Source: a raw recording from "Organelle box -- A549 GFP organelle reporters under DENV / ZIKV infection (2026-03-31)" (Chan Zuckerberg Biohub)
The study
Live human lung adenocarcinoma A549 cells, each well carrying one GFP-tagged organelle marker, are imaged in 3D every 6 h on a spinning-disk confocal, in two uninfected wells, a dengue-infected well and a Zika-infected well. For this marker the archive has 9 dengue, 9 Zika and 17 uninfected fields.

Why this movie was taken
It is one field of dengue well C2, part of a collection for comparing organelles and cell form across conditions; it was not picked for what it shows and may be uneventful. Left: GFP-tagged TOMM20, marking the mitochondrial outer membrane, as a maximum projection that may not span the cells' whole depth (gamma 0.7; brightest parts can saturate). Right: label-free phase, one plane. Only 4 frames, at 0, 6, 12 and 18 h after the first; cells can move, divide or detach unseen between them. Filming began a few hours after virus was added; exact delay and dose are not given. Scale 0.352 µm per pixel. No channel reports which cells are infected, and there is no correction for bleaching, drift or focus. Fields of one well may overlap and are not independent replicates.

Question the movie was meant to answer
Do the mitochondrial network, cell shape or cell number change over 18 h in a dengue-exposed well, and if so, in which cells and when?

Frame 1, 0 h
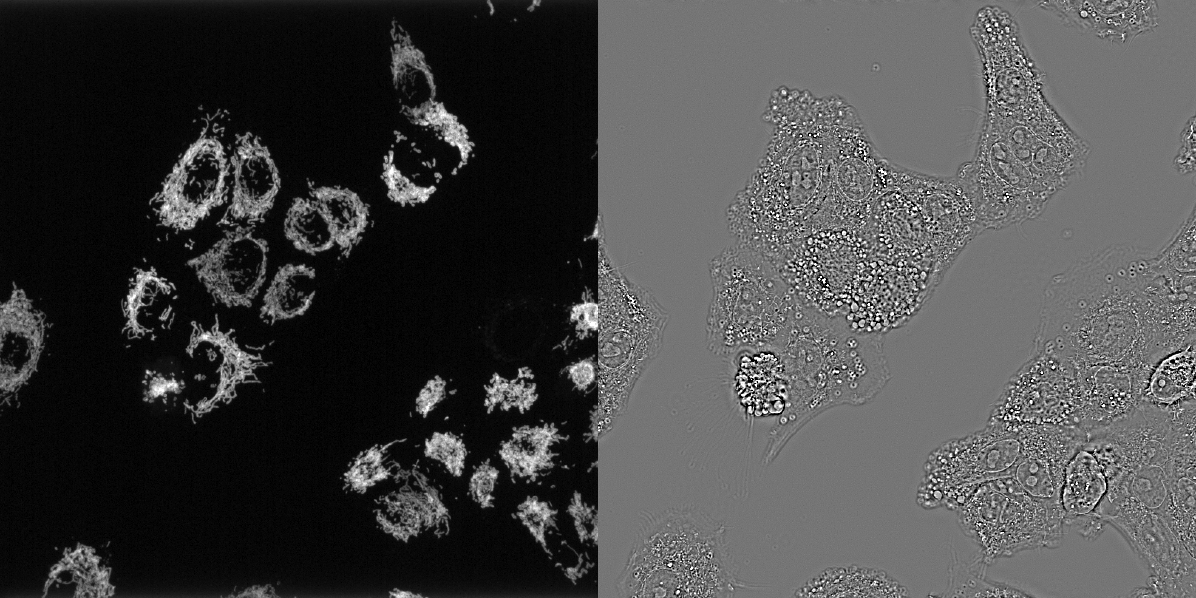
These are A549 lung epithelial cells, growing as flat, cohesive islands with bare substrate between them. TOMM20 is an import receptor in the mitochondrial outer membrane, so its GFP tag outlines the organelle without reporting membrane potential or respiration. Mitochondria constantly fuse, divide and travel along microtubules, and the balance sets whether a cell holds long tubules or short pieces. Dengue replicates on ER membranes that contact mitochondria. In other work its NS4B protein promoted elongation by restraining the fission factor DRP1, while its protease cleaved mitofusins, which favours fragmentation, so either outcome is plausible here.

At this first time point most cells keep threadlike mitochondria gathered around the nucleus, some reaching outward as thin tubules. Neighbours already differ: in the lower-right island, one cell spreads a loose filamentous network while others hold dense, compact clusters. One large cell there has barely detectable TOMM20-GFP, probably reflecting low expression of the tag.

Several cells in the upper island are packed with refractile vesicles or droplets, and a rounded, granular cell at its edge has only a small mitochondrial clump, suggesting stress or death. Two rounded cells in the other island could be dying, loosely attached or entering division. None of this identifies infection; it is the baseline for later change.

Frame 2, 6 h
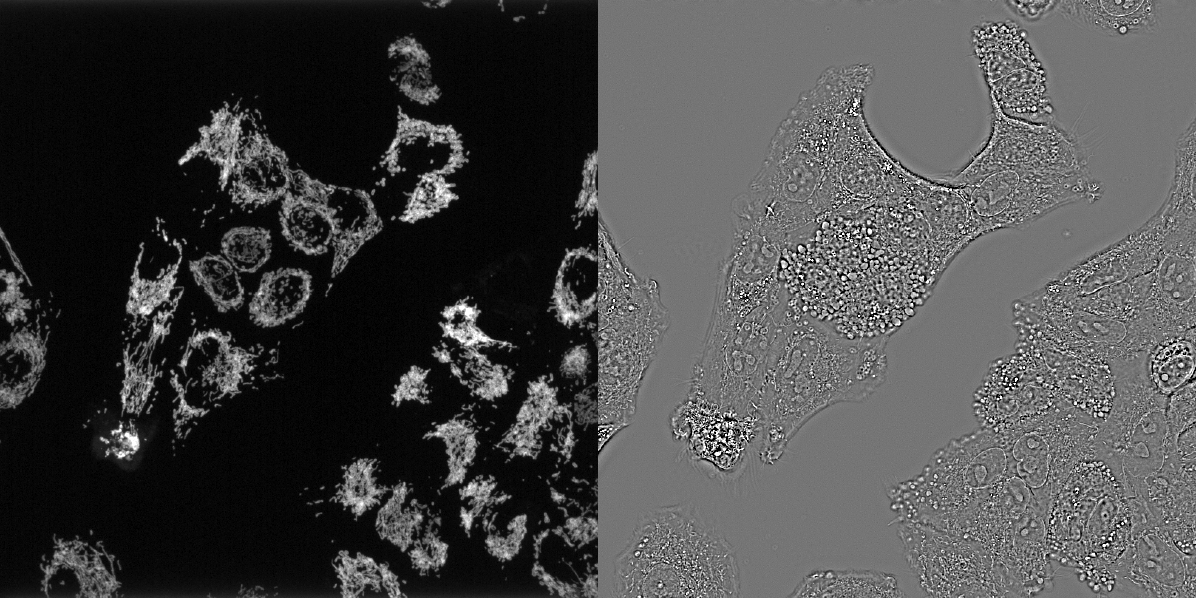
Over these six hours both islands spread and remodel by crawling and pulling, with no shared mitochondrial change. The right-hand island grows most, its cells flattening over bare substrate and closing a notch, so TOMM20 covers about 20% of the field instead of 15%; some cells may also have crawled in. In the upper island, cells along the free edge form a smooth concave arc, probably under actomyosin tension. At its left margin two nuclei now lie end to end where one was clear, and the lower cell's mitochondria run in parallel threads along its long axis, as expected if they follow microtubules.

The vesicle-packed patch remains, yet TOMM20 there still outlines rings of threads around the nuclei. Three rings lie there where two did before; division or inward movement could explain that. The island's upper tip has shortened and filled with vesicles, and it now holds two overlapping nuclei with a mitochondrial lobe over each, which suggests a recent division as much as retraction.

The granular edge cell persists, flatter, with its bright mitochondrial clump. The upper island's lower-edge cell looks denser, with shorter pieces. In the other island one rounded cell remains; a flat granular cell near the other's site may be that cell respread. None of this can be assigned to dengue.

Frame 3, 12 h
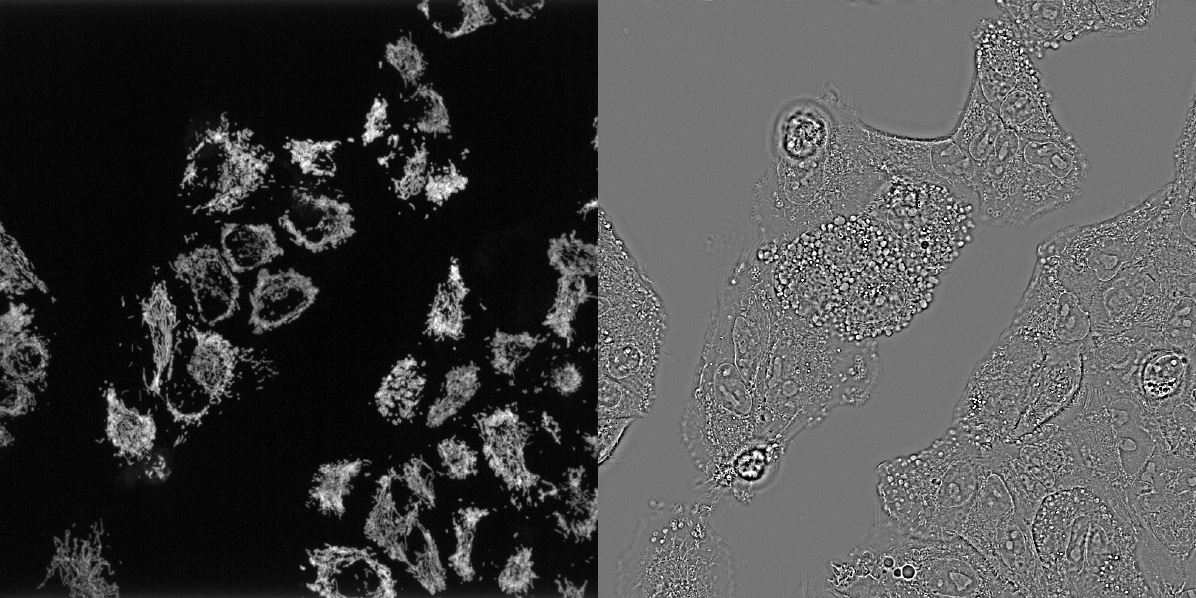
Cells keep crawling and probably dividing, while one edge cell may be dying. In the upper island's right-hand arm, three mitochondrial territories have become five, with small, closely packed nuclei; the tip, which held two overlapping nuclei, now looks like two cells. Unseen divisions that shared the network between daughters would explain this. The granular cell at the lower tip has condensed into a refractile sphere and its TOMM20 has fallen to about a third. Condensation favours death, but the dimming could also come from the rounded cell rising out of the imaged depth. Another rounded body, nearly without TOMM20, lies beside an intact nucleus at the upper-left edge and could be a dead or extruded cell.

The vesicle-packed region now takes in one more nucleus toward the arm, yet its perinuclear mitochondrial rings persist. In the other island, a flat edge cell holds separate, stubby mitochondria, less connected than in its neighbours, consistent with fission or swelling; its earlier identity is uncertain. A rounded cell seen there at 6 h apparently remains round with a compact network, arguing against ordinary mitosis, which lasts about an hour.

There is still no well-wide mitochondrial shift, and these scattered changes cannot be assigned to dengue.

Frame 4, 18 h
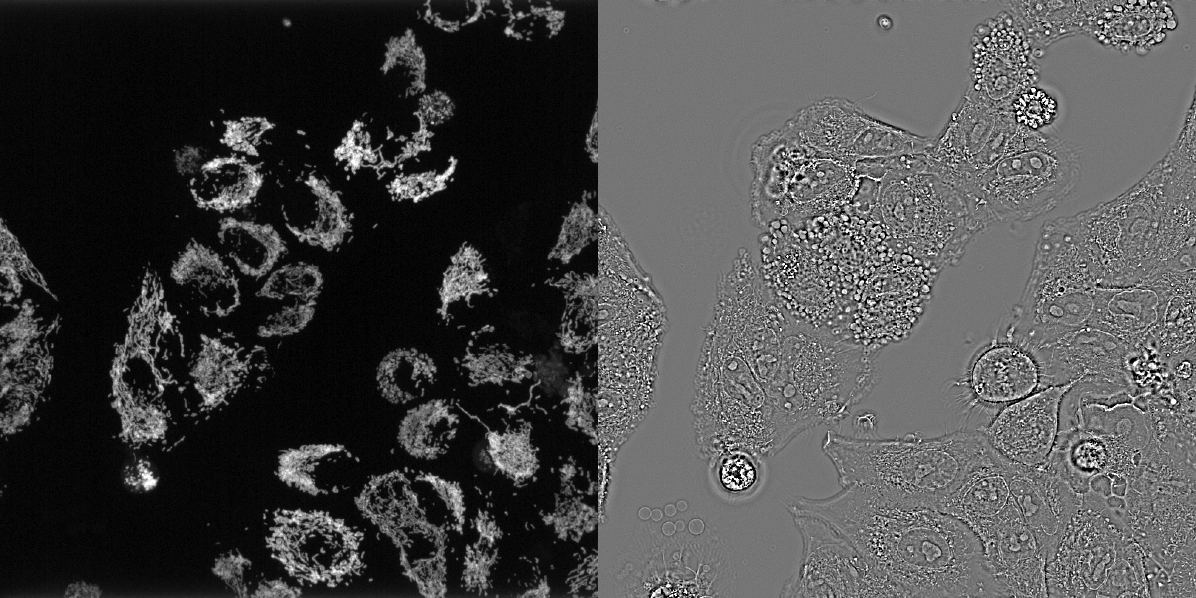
One cell at the right-hand island's edge is most likely dividing, while a few others nearby die or pull apart. It has rounded up on radiating retraction fibres. Phase shows no nuclear outline but a granular band across its middle, probably a metaphase plate, and TOMM20 shows short mitochondria excluded from that zone, as expected when fission breaks up the network for sharing between daughters. It sits where the stubby-mitochondria cell was at 12 h and may be that cell.

Deeper in this island, the long-rounded cell is replaced by irregular granular remains with hazy TOMM20, consistent with death. Gaps open beside it and around a small refractile body. A mitochondrial strand about 12 µm long leaves a compact network across a flat part of the cytoplasm, and a second, separate strand follows the gap's rim. The island otherwise keeps filling its area.

The round body at the upper island's left edge has also become granular remains with diffuse TOMM20, with a gap nearby. The vesicle-packed patch keeps its perinuclear networks but the cell on its arm side is now flat and nearly clear; a vesicle-filled cell in the arm has rounded. The lower-tip sphere again contains bright TOMM20. The lower-left cell has retracted, leaving fibres and bleb-like spheres, with only a small hazy clump visible at the field's edge. Most cells keep threads, and dengue remains only one possible cause.

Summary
A549 cells crawl as cohesive islands, while mitochondrial fusion, fission and microtubule transport shape the networks that TOMM20-GFP outlines. At 0 h most cells hold threads around the nucleus, but neighbours already differ in compactness and in tag level. By 6 h the right-hand island has spread over bare substrate, the upper island has pulled into a concave edge, and one cell at its left margin has mitochondria aligned along its length. By 12 h mitochondrial territories have increased in the upper island's arm, probably through unseen divisions, and one right-hand cell holds separate, stubby mitochondria. By 18 h a cell at that site has rounded with what looks like a metaphase plate. The long-rounded cell nearby and a round body in the upper island have become granular remains with hazy TOMM20, and gaps have opened beside them. The lower-left cell, threadlike at 12 h, has retracted to the field's edge beside bleb-like spheres, suggesting stress or death. Vesicle-packed cells keep perinuclear networks throughout, and most other cells keep threads.

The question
Partly. There is no field-wide mitochondrial shift: network connectedness drifts only slightly, as in three uninfected fields, though the same measure picks out the stubby-mitochondria cell at 12 h. Local changes appear in that cell, probably the one dividing at 18 h, and in the right-hand, upper-left and lower-left cells disrupted at 18 h. Cell shape changes in every interval, mostly through ordinary crawling and spreading. TOMM20 area rises from about 15% to 23% of the field, within the range of growth in uninfected fields, so the population expands despite a few losses; exact number is uncertain because cells also cross the field edges. Without an infection marker or closer time points, the movie cannot say whether dengue caused the losses, or which cells carry virus.

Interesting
1. Vesicle-packed cells keep mitochondria close around the nucleus for 18 h. An uninfected field holds similar cells with similar rings, so dengue is not needed for this. The vesicles may be lipid droplets, swollen endolysosomes or lamellar bodies, which A549 cells can form in long culture [PMC5085087]. I am confident of the association, not the cause. Lipid dye and LAMP1 staining would test it.

2. Stubby mitochondria at 12 h may precede division at the same site at 18 h. Mitochondria fragment in G2 before mitosis in other cultured cells [PMC3542011], so this may be cell-cycle fission and not stress. Mitosis at 18 h is likely; identity across six hours is not certain. Imaging every few minutes with a DNA reporter, then staining for viral antigen, would test it.

3. At 18 h one mitochondrial strand crosses flat cytoplasm from a compact network, and another follows the rim of a gap. The first probably lies inside the cell's own thin lamella, the second in an edge left as cells pulled apart; neither is shown to bridge cells. Similar strands appear in an uninfected field. A membrane label and fast 3D imaging would show what contains them.

